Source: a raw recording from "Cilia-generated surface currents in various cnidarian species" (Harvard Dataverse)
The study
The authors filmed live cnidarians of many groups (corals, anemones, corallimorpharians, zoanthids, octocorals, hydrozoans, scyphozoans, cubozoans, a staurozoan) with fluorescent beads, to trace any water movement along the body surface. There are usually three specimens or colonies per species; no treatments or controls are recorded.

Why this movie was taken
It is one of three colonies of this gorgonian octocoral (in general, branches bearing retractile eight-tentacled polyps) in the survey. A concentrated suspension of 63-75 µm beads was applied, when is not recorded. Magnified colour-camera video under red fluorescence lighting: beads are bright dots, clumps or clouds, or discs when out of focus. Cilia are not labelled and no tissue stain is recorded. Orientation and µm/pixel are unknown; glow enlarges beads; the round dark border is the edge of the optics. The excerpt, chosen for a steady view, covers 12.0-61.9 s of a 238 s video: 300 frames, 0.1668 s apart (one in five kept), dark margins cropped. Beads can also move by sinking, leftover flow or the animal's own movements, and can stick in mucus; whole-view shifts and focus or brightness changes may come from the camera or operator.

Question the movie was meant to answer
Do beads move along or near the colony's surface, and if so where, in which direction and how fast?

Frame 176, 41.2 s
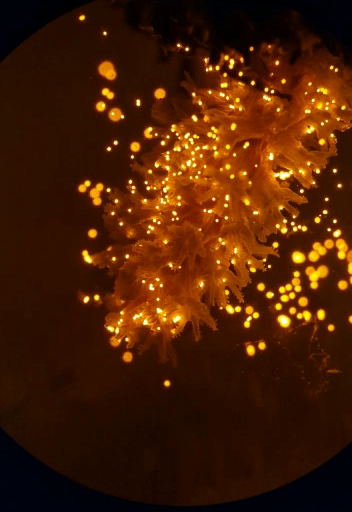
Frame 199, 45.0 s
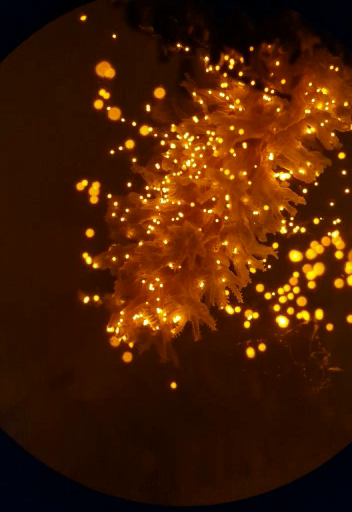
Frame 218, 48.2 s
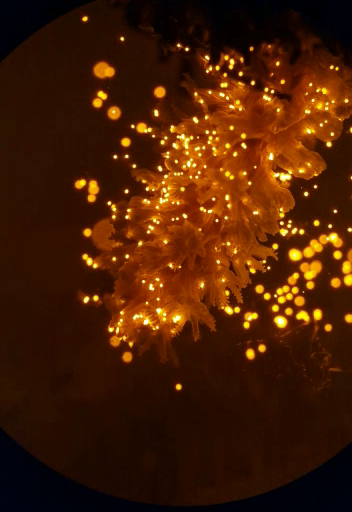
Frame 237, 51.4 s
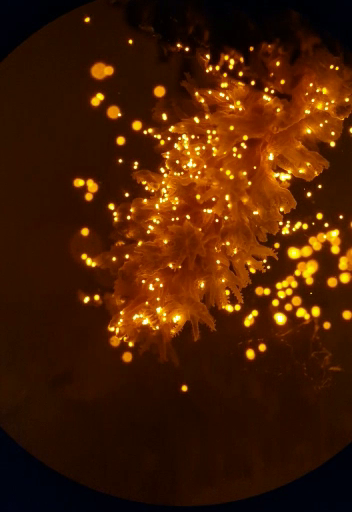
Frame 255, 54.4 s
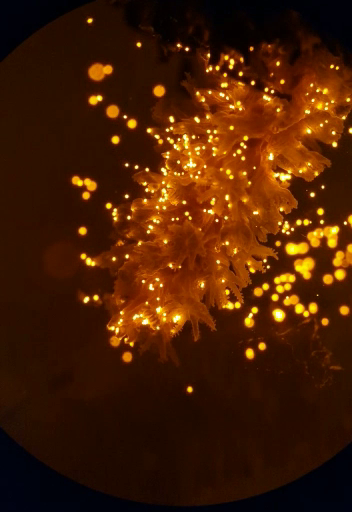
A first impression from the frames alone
Near-synchronous but spatially bounded tentacle folding of polyps on opposite sides of the branch. Seen: within about 0.2 s around 44.9-45.0 s, upper crowns on both edges start to draw in. By about 46 s the fringed clump-side tentacles are smooth rounded lobes, and a mid-branch approach-side polyp follows about 0.5 s later. Central and lower polyps keep open crowns, and free beads keep their drift. Known: octocoral colonies can conduct excitation between polyps through nerve nets. Inference: a conducted response that dies out along the branch, or a local stimulus out of view. The tentacles fold but the polyps do not visibly withdraw, so this may be a graded, low-level response. The background mentions only generic animal movement.

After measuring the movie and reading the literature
Sea-plume polyps briefly fold their tentacles together
Once in a 50-second clip, about four or five polyps on both sides of a soft-coral branch curled their tentacles within roughly a second, without a camera jolt or light change and without visibly pulling in; whether a signal passed between them is untested.

First, what went against the larger claim: a conducted wave was looked for and not found. Onset times of stuck beads do not rise with distance from any origin better than shuffled data (p 0.43; half-times p 0.24). Conduction speed, nerve block and controlled touch cannot be tested in this file. The event occurs once here and in 0 of 2 other colonies.

What is seen is nonetheless a real animal movement. Tissue activity reaches 43 of 141 cells at frame 198, against at most 9 at any interval outside 197-202. By eye about four or five crowns fold: two or three on the right edge become smooth lobes by frame 201-202, one at the upper left folds at 198-200 and one mid-left at 201-202. Half-displacement times run from about 198.3 at the centre and upper left, through 199.0-199.9 on the upper right edge, to 201.3-202.4 mid-left. The mid-left polyp, though nearer the centre than parts of the right edge, finishes last, which does not suit one steady wave. Lobes remain for over 4 s and partly reopen; no polyp visibly withdraws.

A control added for this version narrows the extent. Resting beads on tissue moved more than half a pixel in 45 of 130 cases, against 10-24% in 11 other windows. The excess lies at y 100-250. It includes the band at 200-250 (14 of 28), so some central tissue did move; the 250-300 band (6 of 20) and both ends do not exceed controls.

Artefacts are unlikely. Tip and debris are still, brightness is steady, and a true light step in colony #3 triggered the detector without folding. Water is less clear than I first wrote: velocity change at 198 is tiny, but 11 of 34 off-tissue beads left their trend by over 1.2 px, against 2-9 in controls. That could be a weak disturbance that caused the folding, or water moved by it.

I put conduction through the colony at about 50%, a shared unseen stimulus at 30%, and mechanical coupling at 13%. The cause is untested. The nearest opened paper, on a sea pen, describes a nervously spread retraction and light wave after pinching (PMC13245900). What remains new is one bounded tentacle flexion without visible withdrawal in one gorgonian colony. The source paper passages read do not mention it. The rest of the 238 s at full frame rate, or a controlled touch, would decide.

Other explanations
1. Shared stimulus to several polyps (slight water movement, cue, vibration, or touch outside the view): about 30%. For: near-simultaneous onset without a distance law; 11 of 34 off-tissue beads off trend versus 2-9 in controls. Against: no tip or debris shift, only a tiny velocity change, no excess movement at y 50-100 or 250-350.
2. One or two folding polyps pull neighbours mechanically or hydraulically: about 13%. For: sub-pixel movements between crowns. Against: full bending in separate crowns on opposite edges.
3. Independent bead contacts coinciding: about 5%. For: beads drift against tentacles, one near a right-edge tip. Against: no landing visible at the first movers in the frames inspected, 193-198; not a full contact analysis.
4. Camera, light, splice or codec artefact: under 2%.

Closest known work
PMC13245900 (opened by keyword passages): sea pen Pennatula phosphorea. Same: an octocoral colony, polyp retraction, and a light wave attributed to nervous conduction. Differs: pinched, luminous species, full retraction. Left as new: one unprompted-looking, bounded tentacle flexion without visible withdrawal in one gorgonian colony, mechanism untested.
PMC13111671 (opened): the source study; absence of surface currents only.
PMC7287070 (search hit, not opened): GLWamide and polyp contraction in a stony coral.
PMC12377810 (search hit, not opened): rhythmic pulsation in pulsating corals.
Classical octocoral conduction studies are a lead from memory, not found in the searches.

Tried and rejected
Jolt by registration: none. Light step: none in main, large in colony #3. Travelling wave: origin-free fit with 200 shuffles not significant; half-time against distance from the central crown gives Spearman 0.46, p 0.02, but that origin was chosen after the fact, beads on one crown are not independent, and first onset gives 0.32, p 0.12. Water pulse: small and not fully excluded. Movement in the 250-300 band as part of the response: withdrawn after the 11-window control. Bead landing at the first movers: none seen. Colony #3 frames 153-155 as a repeat: light step. Colony #2 frame 30: mostly a sub-pixel whole-tissue shift. Colony #2 frames 161 and 238: no evident fold.
Could data handling make it? Playback is one frame in five, so order within 0.167 s is lost and near-synchrony is only known to that limit. The view is a projection, so depth order and crowns behind the branch are unseen. The excerpt was chosen for a steady view, so rate cannot be judged. No averaging over movies was used. None of these can turn fringed crowns into lobes.

